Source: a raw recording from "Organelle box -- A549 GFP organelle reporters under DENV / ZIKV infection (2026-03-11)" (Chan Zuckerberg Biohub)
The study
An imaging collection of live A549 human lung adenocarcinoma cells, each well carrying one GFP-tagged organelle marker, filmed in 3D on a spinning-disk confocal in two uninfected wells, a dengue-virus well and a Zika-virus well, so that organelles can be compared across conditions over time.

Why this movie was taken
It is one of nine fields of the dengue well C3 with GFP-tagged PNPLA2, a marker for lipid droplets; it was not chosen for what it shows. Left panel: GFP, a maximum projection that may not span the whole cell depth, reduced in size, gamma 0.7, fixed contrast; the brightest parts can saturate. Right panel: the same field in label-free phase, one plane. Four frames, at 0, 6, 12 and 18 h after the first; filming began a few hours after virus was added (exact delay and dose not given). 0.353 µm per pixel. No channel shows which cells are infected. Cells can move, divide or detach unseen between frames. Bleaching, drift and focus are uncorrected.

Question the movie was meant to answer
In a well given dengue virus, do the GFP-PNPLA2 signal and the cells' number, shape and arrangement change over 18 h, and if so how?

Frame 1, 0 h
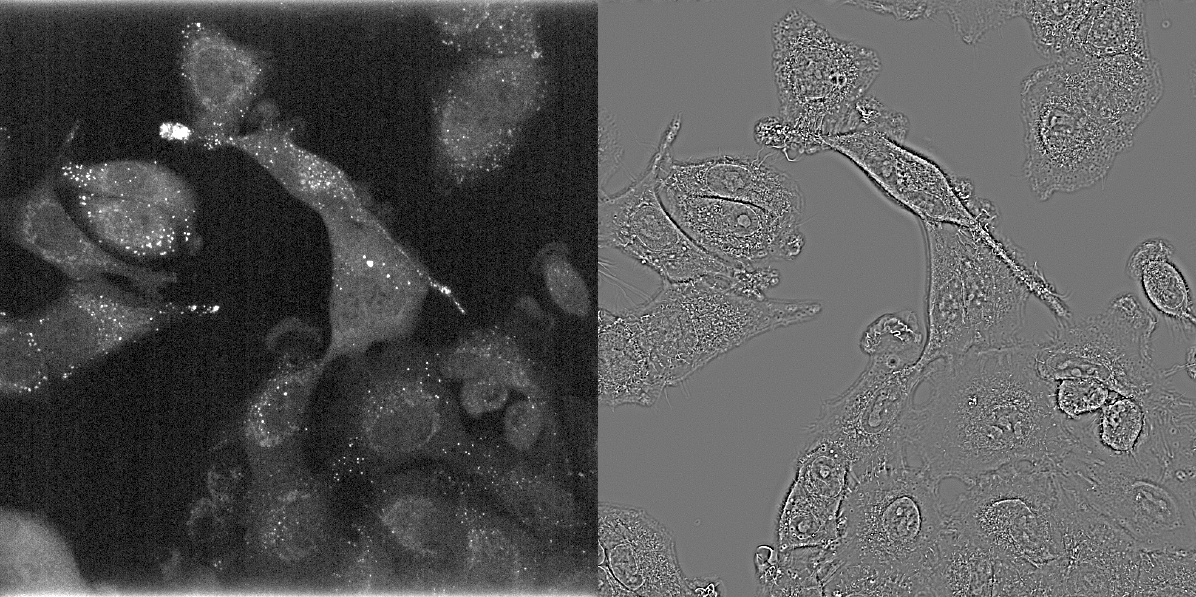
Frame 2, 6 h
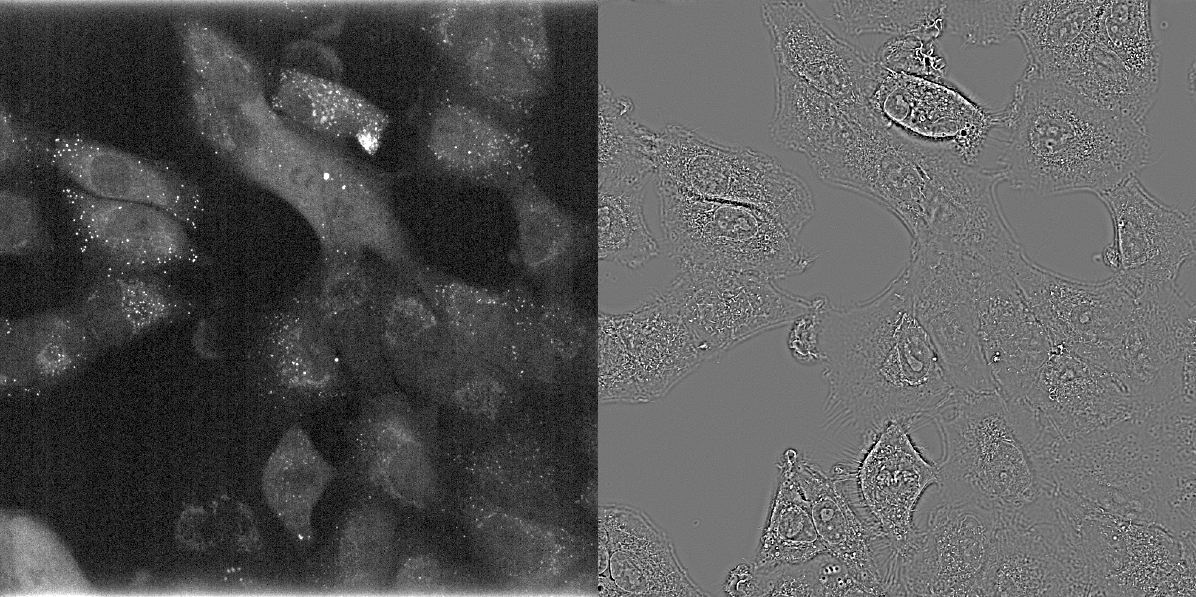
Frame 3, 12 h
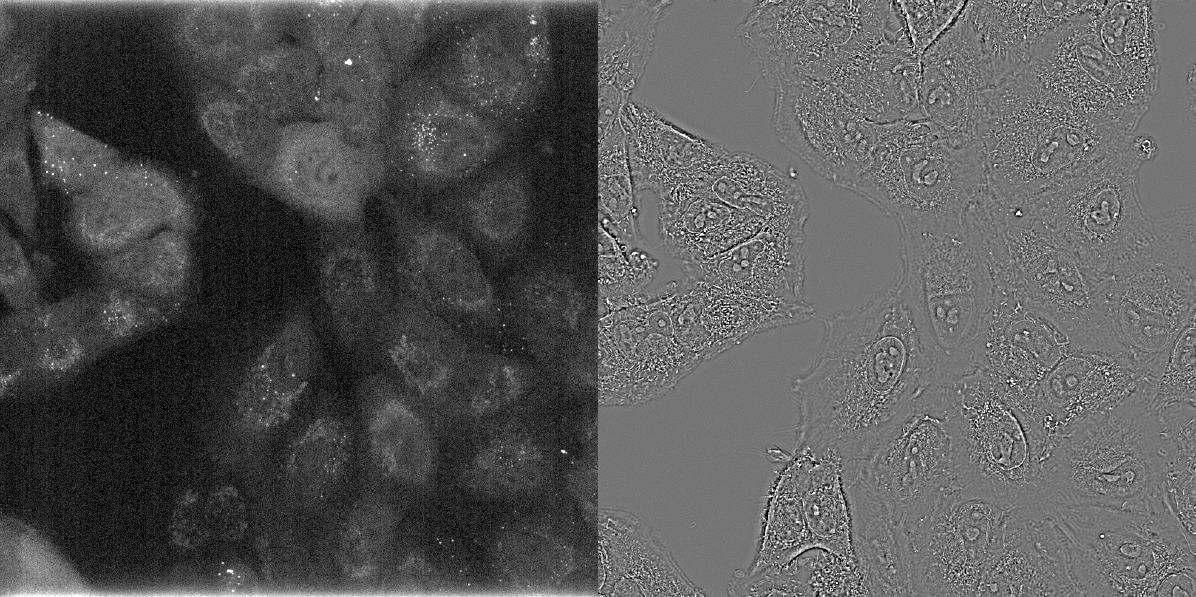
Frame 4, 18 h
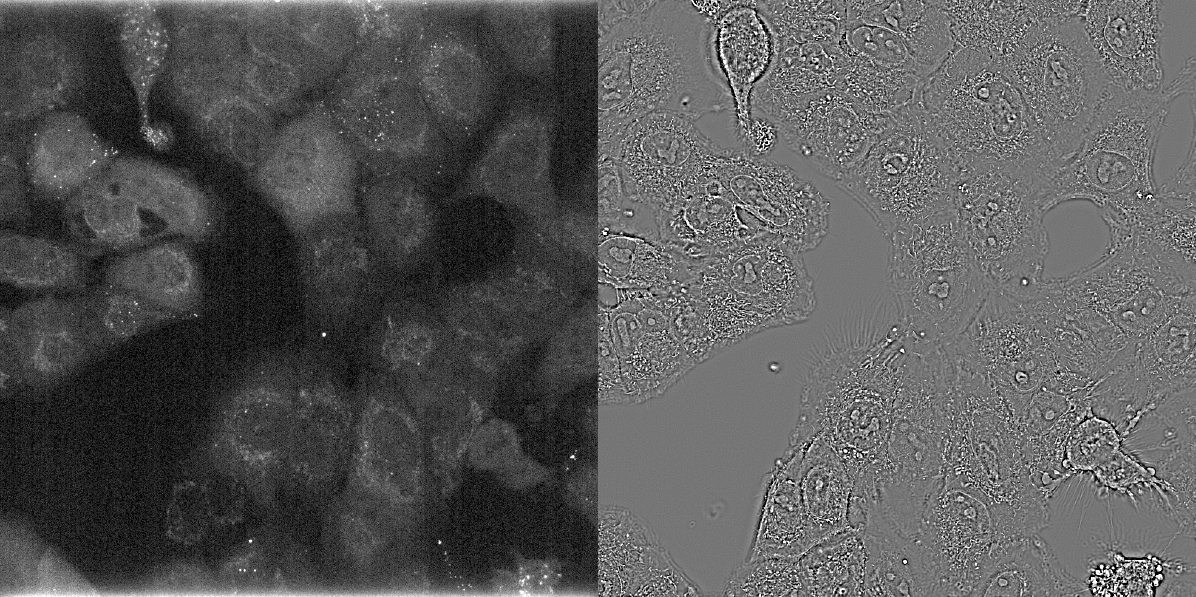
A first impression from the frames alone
Lipase puncta are lost in one main step between 6 and 12 h, while diffuse lipase stays level. The notes count bright puncta at 584, 485, 241 and 216 over the four frames, with level median diffuse signal and equally sharp survivors. The frames agree: many spread cells have lost their puncta by 12 h. A step rather than steady decay argues against bleaching and suggests a timed change, such as a droplet-consumption phase, lipophagy, or lipase leaving droplets. Other work describes both droplet loss and droplet gain with dengue, so the timing matters. Infection of these cells is not shown.

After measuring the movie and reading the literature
Fat-droplet lipase spots dwindle in dengue-virus well
In three of three filmed fields of one dengue-virus well, lung cells lose about 40 to 60 % of the bright spots of a fat-droplet enzyme over 18 hours, mostly after hour 6, while two of two uninfected fields do not lose spots overall; whether the virus causes this is untested, and the single sudden step first reported is seen in only one of the three fields.

What is missing comes first: nothing here marks infected cells, stains lipid, gives full depth or replicates the dengue well. Cause and mechanism are therefore untested.

GFP-PNPLA2 (the lipase ATGL) sits partly diffuse and partly on puncta that are presumably lipid droplets. The first reader saw puncta lost in one step at 6-12 h. In this field the loss is real: 343, 355, 172 and 140 puncta by a local-noise threshold, and 77 to 17 peaks between 6 and 12 h in the one pair outlined by hand.

In 3 of 3 fields of the dengue well counts fall, to 0.41, 0.42 and 0.57 of the start; 2 of 2 uninfected fields end at 0.99 and 1.40. The one-step form holds in 1 of 3: in the other two, density falls on from 12 to 18 h. Even here, correcting for poorer spot detection early suggests some loss before 6 h. 'Diffuse level' holds only from 6 h: inside the phase footprint the signal drops 29 %, nearly all before 6 h.

Measurements against the reading: uninfected A3 density falls to 0.60, its count dips at 6 h, and its detection-corrected count falls about a quarter; dengue field 5 against A3 has an interval reaching 1.05; the Zika field's density change equals A3's; the uninfected wells differ from each other. Bootstrap intervals describe variation inside a field, not between wells.

Could imaging make it? A blur of 1.2 px would cut the first frame's count to 148. But the brightest spots get narrower in this movie, and loss occurs at all distances from the cell edge. Spots widen in dengue field 5, so blur may add to its loss. The GFP is a projection that may not span the cells, and puncta leaving its range would not be noticed. Bleaching fails: uninfected B3 dims and gains puncta.

Nearest opened work: dengue depletes droplets through autophagy in hepatocytes (PMC3185800), with decreases listed for Huh-7.5, HeLa and HepG2 and none for A549 (PMC11051834). Astrocytes show an early rise instead (PMC8280141). The remainder as new is A549, a live ATGL reporter and timing. The record holds no such analysis.

Verdict: a real decline in one dengue well, larger than in the uninfected fields opened, with infection as cause at about 0.4. A plausible new case of a known effect. Decisive: full stacks of all fields, replicate wells, a lipid dye and viral antigen staining.

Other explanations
1) Well-to-well difference unrelated to virus (plating, inoculum, medium, position): about 0.3. For: one dengue well; the two uninfected wells differ 1.6-fold in density at 18 h (16.1 v 25.6) and in count change (0.99 v 1.40). Not testable here.
2) Ordinary culture change (spreading, crowding, medium use): about 0.2. For: uninfected A3 density falls to 0.60 [0.44-0.80], and A3's recovery-corrected count falls about 24 % (591 -> 448, my arithmetic). Against: A3 at footprint 0.89 has density 16.1, dengue 5 at 0.78 has 6.9.
3) Blur or projected-range drift: about 0.1. For: blurring frame 1 by 1.2 px cuts 343 spots to 148, close to the observed loss, so counts are sensitive to blur; in dengue 5 spot width rises 0.89 -> 1.08 (top 80: 0.97 -> 1.11), so some of that field's loss may be blur. Against: in the main movie the top spots narrow, in dengue 7 they go 0.99 -> 0.84, loss is at all distances from the cell edge, halo outside cells does not rise (12/12/9/6). Planes missed by the projection would not change width, so this is not excluded.
4) Bleaching: about 0.03. Against: uninfected B3 inner diffuse signal falls 115 -> 78 while counts rise 346 -> 470.
5) As mechanism rather than cause: lipase leaves droplets that persist, against droplets consumed. Undecided; the puncta hold only about 5 % of cell signal, too little for released lipase to show in the diffuse level.
6) Departing rounded cells and debris: contributes to early bright objects; the left pair loses its own puncta.

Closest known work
Nearest, PMC3185800 (opened): dengue lowers droplet volume and triglyceride through autophagy in hepatocytes. Same direction; differs in cell type, readout and in having infection and autophagy tests.
PMC11051834 (opened): its Table 1 lists dengue decrease in Huh-7.5, HeLa and HepG2 and increase in BHK and leukocytes/macrophages; no dengue entry for A549.
PMC8175637 (opened): dengue lipophagy through AMPK and AUP1-NS4A.
PMC9667116 (opened): Zika lowers droplet number and size in Huh7 at 24 h.
PMC8280141 (opened): droplets RISE at 8 h with dengue or Zika in astrocytes; opposite direction.
PMC9604479 (opened): A549 holds many droplets and they aid starvation survival; background for the culture rival.
PMC3669214 (abstract only): the C-terminal part of GFP-fused PNPLA2 targets droplets. PMC10171163 (abstract only): virus-triggered lipophagy and Aup1. PMC12621716 (short stub only).
What is left as new, if infection were shown: A549 cells, a live ATGL reporter, and loss mostly after 6 h of filming.

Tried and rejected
Single synchronous step: seen in 1 of 3 dengue fields. Bleaching: rejected on B3. Uniform blur: rejected for the main movie and dengue 7 by spot width, not fully for dengue 5. Fixed-threshold counts alone: false peaks reach 169 against 706, so repeated with local noise, injection and bootstrap. Zika as a second case of virus-linked loss: its density change cannot be told from uninfected A3. Phase footprint of the last Zika frame is 0.94, so its edge profile is unreliable. Puncta per cell was not measured except in the left pair.

